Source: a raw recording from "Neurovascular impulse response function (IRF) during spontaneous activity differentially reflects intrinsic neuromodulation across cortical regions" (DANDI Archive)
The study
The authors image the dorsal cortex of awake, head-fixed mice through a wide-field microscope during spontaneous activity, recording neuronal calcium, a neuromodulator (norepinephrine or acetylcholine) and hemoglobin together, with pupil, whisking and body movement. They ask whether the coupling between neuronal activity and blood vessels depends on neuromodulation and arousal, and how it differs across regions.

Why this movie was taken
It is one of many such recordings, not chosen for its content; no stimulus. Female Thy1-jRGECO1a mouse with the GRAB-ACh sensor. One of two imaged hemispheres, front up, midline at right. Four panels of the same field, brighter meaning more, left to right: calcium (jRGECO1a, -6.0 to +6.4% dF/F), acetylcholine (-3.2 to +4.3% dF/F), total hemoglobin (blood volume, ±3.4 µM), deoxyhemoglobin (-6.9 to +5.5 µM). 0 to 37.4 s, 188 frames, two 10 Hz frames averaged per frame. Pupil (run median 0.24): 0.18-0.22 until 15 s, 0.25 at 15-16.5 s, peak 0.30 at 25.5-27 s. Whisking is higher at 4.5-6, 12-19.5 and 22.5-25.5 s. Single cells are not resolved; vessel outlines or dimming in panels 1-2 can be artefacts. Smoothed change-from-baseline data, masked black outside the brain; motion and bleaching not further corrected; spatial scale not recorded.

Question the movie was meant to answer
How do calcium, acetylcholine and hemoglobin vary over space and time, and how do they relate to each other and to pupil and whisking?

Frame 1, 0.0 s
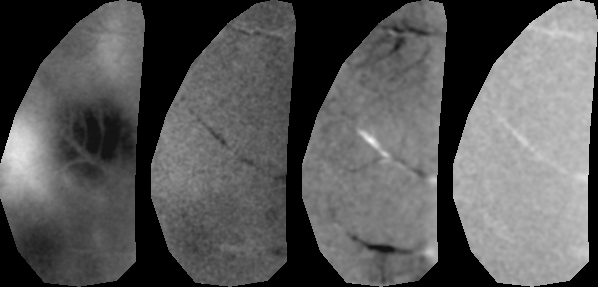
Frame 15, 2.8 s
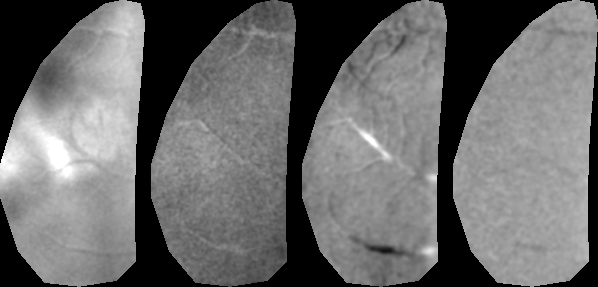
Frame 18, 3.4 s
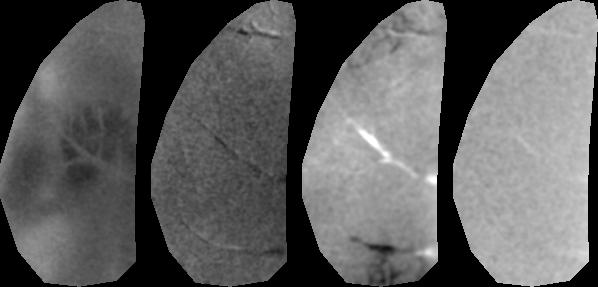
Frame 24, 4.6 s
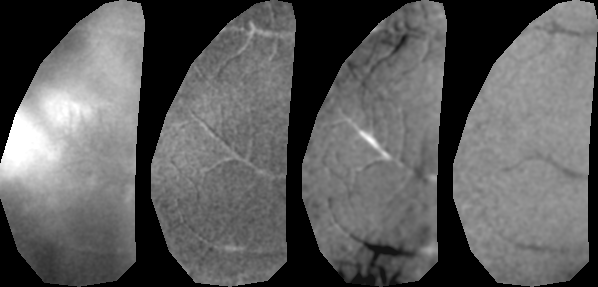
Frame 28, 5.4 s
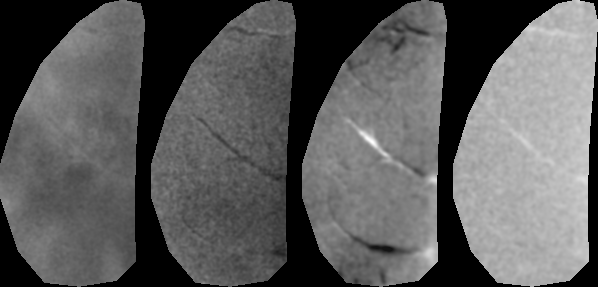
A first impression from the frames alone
One cortical module switches between deep silence and maximal bursting within nearly the same borders. Seen: the lobed territory that is deeply silent at 0.0, 3.4, 27.6-28.0, 29.8, 36.2 and 37.4 s largely matches the one that bursts at 14.4, 15.6 and 23.4-25.6 s. Vessels crossing it are paler in silence and darker in bursts, which argues against absorption as the source. Silence can turn into a burst within 0.6 s (22.6 to 23.2 s). Inference: shared borders suggest a common input or a locally bistable circuit, for example one thalamic territory with limb or trunk drive present or withdrawn. A local sleep-like down state is possible; so is ordinary movement-on, movement-off modulation with a baseline set by frequent movement.

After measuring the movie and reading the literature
Cortical patch: quiet baseline with graded bursts
A sharply bordered patch of mouse sensorimotor cortex does look darkest and brightest within almost the same outline, but roughly half of its local darkness is its ordinary quiet level and its brightness is graded, so this movie does not show a switch between two states.

What cannot be tested comes first. Limb movement, raw fluorescence, the baseline definition and an atlas were not available, so cause, baseline and limb identity are inferred.

The picture is right in this movie. A lobed medial patch is locally dark in 7 of 7 listed silent frames and bright in bursts, within matching borders: Dice 0.86 against 0.46 for shifted masks, and 0.83 and 0.91 when burst and silent frames come from different halves. It rises from -2.9 to +3.6% in 0.6 s. Vessels carry the same signal at 0.81 gain and hemoglobin shows no such patch in silence, against absorption.

The switch reading is not supported here. The patch is darker than its surround in 70% of frames, and the commonest contrast is -0.69%; 6 of 7 listed frames are within 0.6 of that. The quiet-frame map resembles the burst (r 0.87) and makes up 39-60% of the silent contrast over 8 definitions of quiet. If zero is an average that includes the bursts, a resting patch must show its outline in negative. So processing could produce much of the shared outline. Averaging two frames, smoothing and display clipping could not draw it, though clipping flattens burst peaks. The clip mean is not zero (-1.0), so the baseline comes from outside this excerpt.

Patch and ring correlate at 0.95, and 17 of 20 low frames chosen on distant cortex also have a dark patch: the lows are largely shared. Bursts add a patch-specific excess in 3 of 4 movies. Amplitudes are graded here, with 43% of frames in the middle third and one mode not rejected (p 0.41).

Measurements against this reading: an extra dip of 0.54-0.83% remains here, about one residual sd below the quiet line; 2 of 4 movies fail a one-mode test, and two Gaussians stay preferred in 3 of 3 other movies without their largest burst; the offset share in the other movies spans 28-102%; rec_16123993 fits a fixed gain. Whisking goes with the patch in 4 of 4 movies but with the surround too.

The shared outline reaches Dice 0.80 or more in 3 of 5 other movies, one without a visible sharp patch, and is weak in 2. Nearest opened paper: PMC10120783, S1 activation over rest in walking. What is left is the border overlap itself, an ordinary pattern partly made by the baseline. The source paper was not found.

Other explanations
(a) Locally bistable circuit, about 6%. For: skew 1.01 (phase-surrogate p 0.001; skewed in 4 of 4 movies), two Gaussians preferred in 4 of 4 (here BIC 849 against 894), and 2 of 4 movies fail one mode (Silverman p 0.025 and 0.02). Against: one mode not rejected here (p 0.41) or in rec_16123993 (0.15); 43% of frames here are in the middle third of the range, though only 11%, 17% and 29% in the others; frames are autocorrelated and the two positive tests lean heavily on one long burst. Two Gaussians stay preferred in 3 of 3 other movies without the largest burst (here only 711 against 714), so bistability is not excluded there, skew being an equal reading. (b) Local sleep-like suppression, about 8%: the extra dip and frame 1 (patch -4.7, ring -1.6) fit; no electrophysiology. Low frames chosen on distant cortex alone also darken the patch (17 of 20), so the lows are largely shared. (c) Hemodynamic artefact, about 4%: vessel sign and hemoglobin maps oppose it; patch calcium does correlate with deoxyhemoglobin (r -0.59). (d) Fixed gain or expression map, about 7%: slope on the ring rises from 1.10 in the low 80% to a clear burst excess in 3 of 4, but rec_16123993 fits a fixed gain. A common thalamic input is untested and compatible with the main explanation.

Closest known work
Nearest: PMC10120783 (opened at passages): wide-field calcium in seven head-fixed Thy1-GCaMP6f mice; S1 nodes are most activated over rest in steady walking, and activity falls below rest at motorized stopping. Same: somatosensory territory active over rest in movement. Differs: locomotion measured, ICA nodes, no comparison of silent and burst borders. Left as new: only that border overlap, which the common baseline partly produces. PMC7026117 (opened at passages): spontaneous voltage-dye motifs matching limb and whisker templates, including in quiet wakefulness; silence not analysed. PMC10097678 (opened at passages): passive forelimb displacement activates forelimb S1 and M1; evoked. PMC12632314 and PMC4686423 (abstracts only): induced local ON/OFF periods or slow waves.

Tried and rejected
Two-Gaussian fits as proof of bistability: posterior cortex prefers two as well (BIC 787 against 800). The whole-field map correlation (0.41) mixes in distant regions; windowed masks replaced it. An earlier single figure for the quiet offset was replaced by a range over 8 definitions, because it moves with the cut. My earlier statement that the males could not be tested was wrong; both were measured. Not testable: limb movement, raw baseline, electrophysiology, atlas registration.

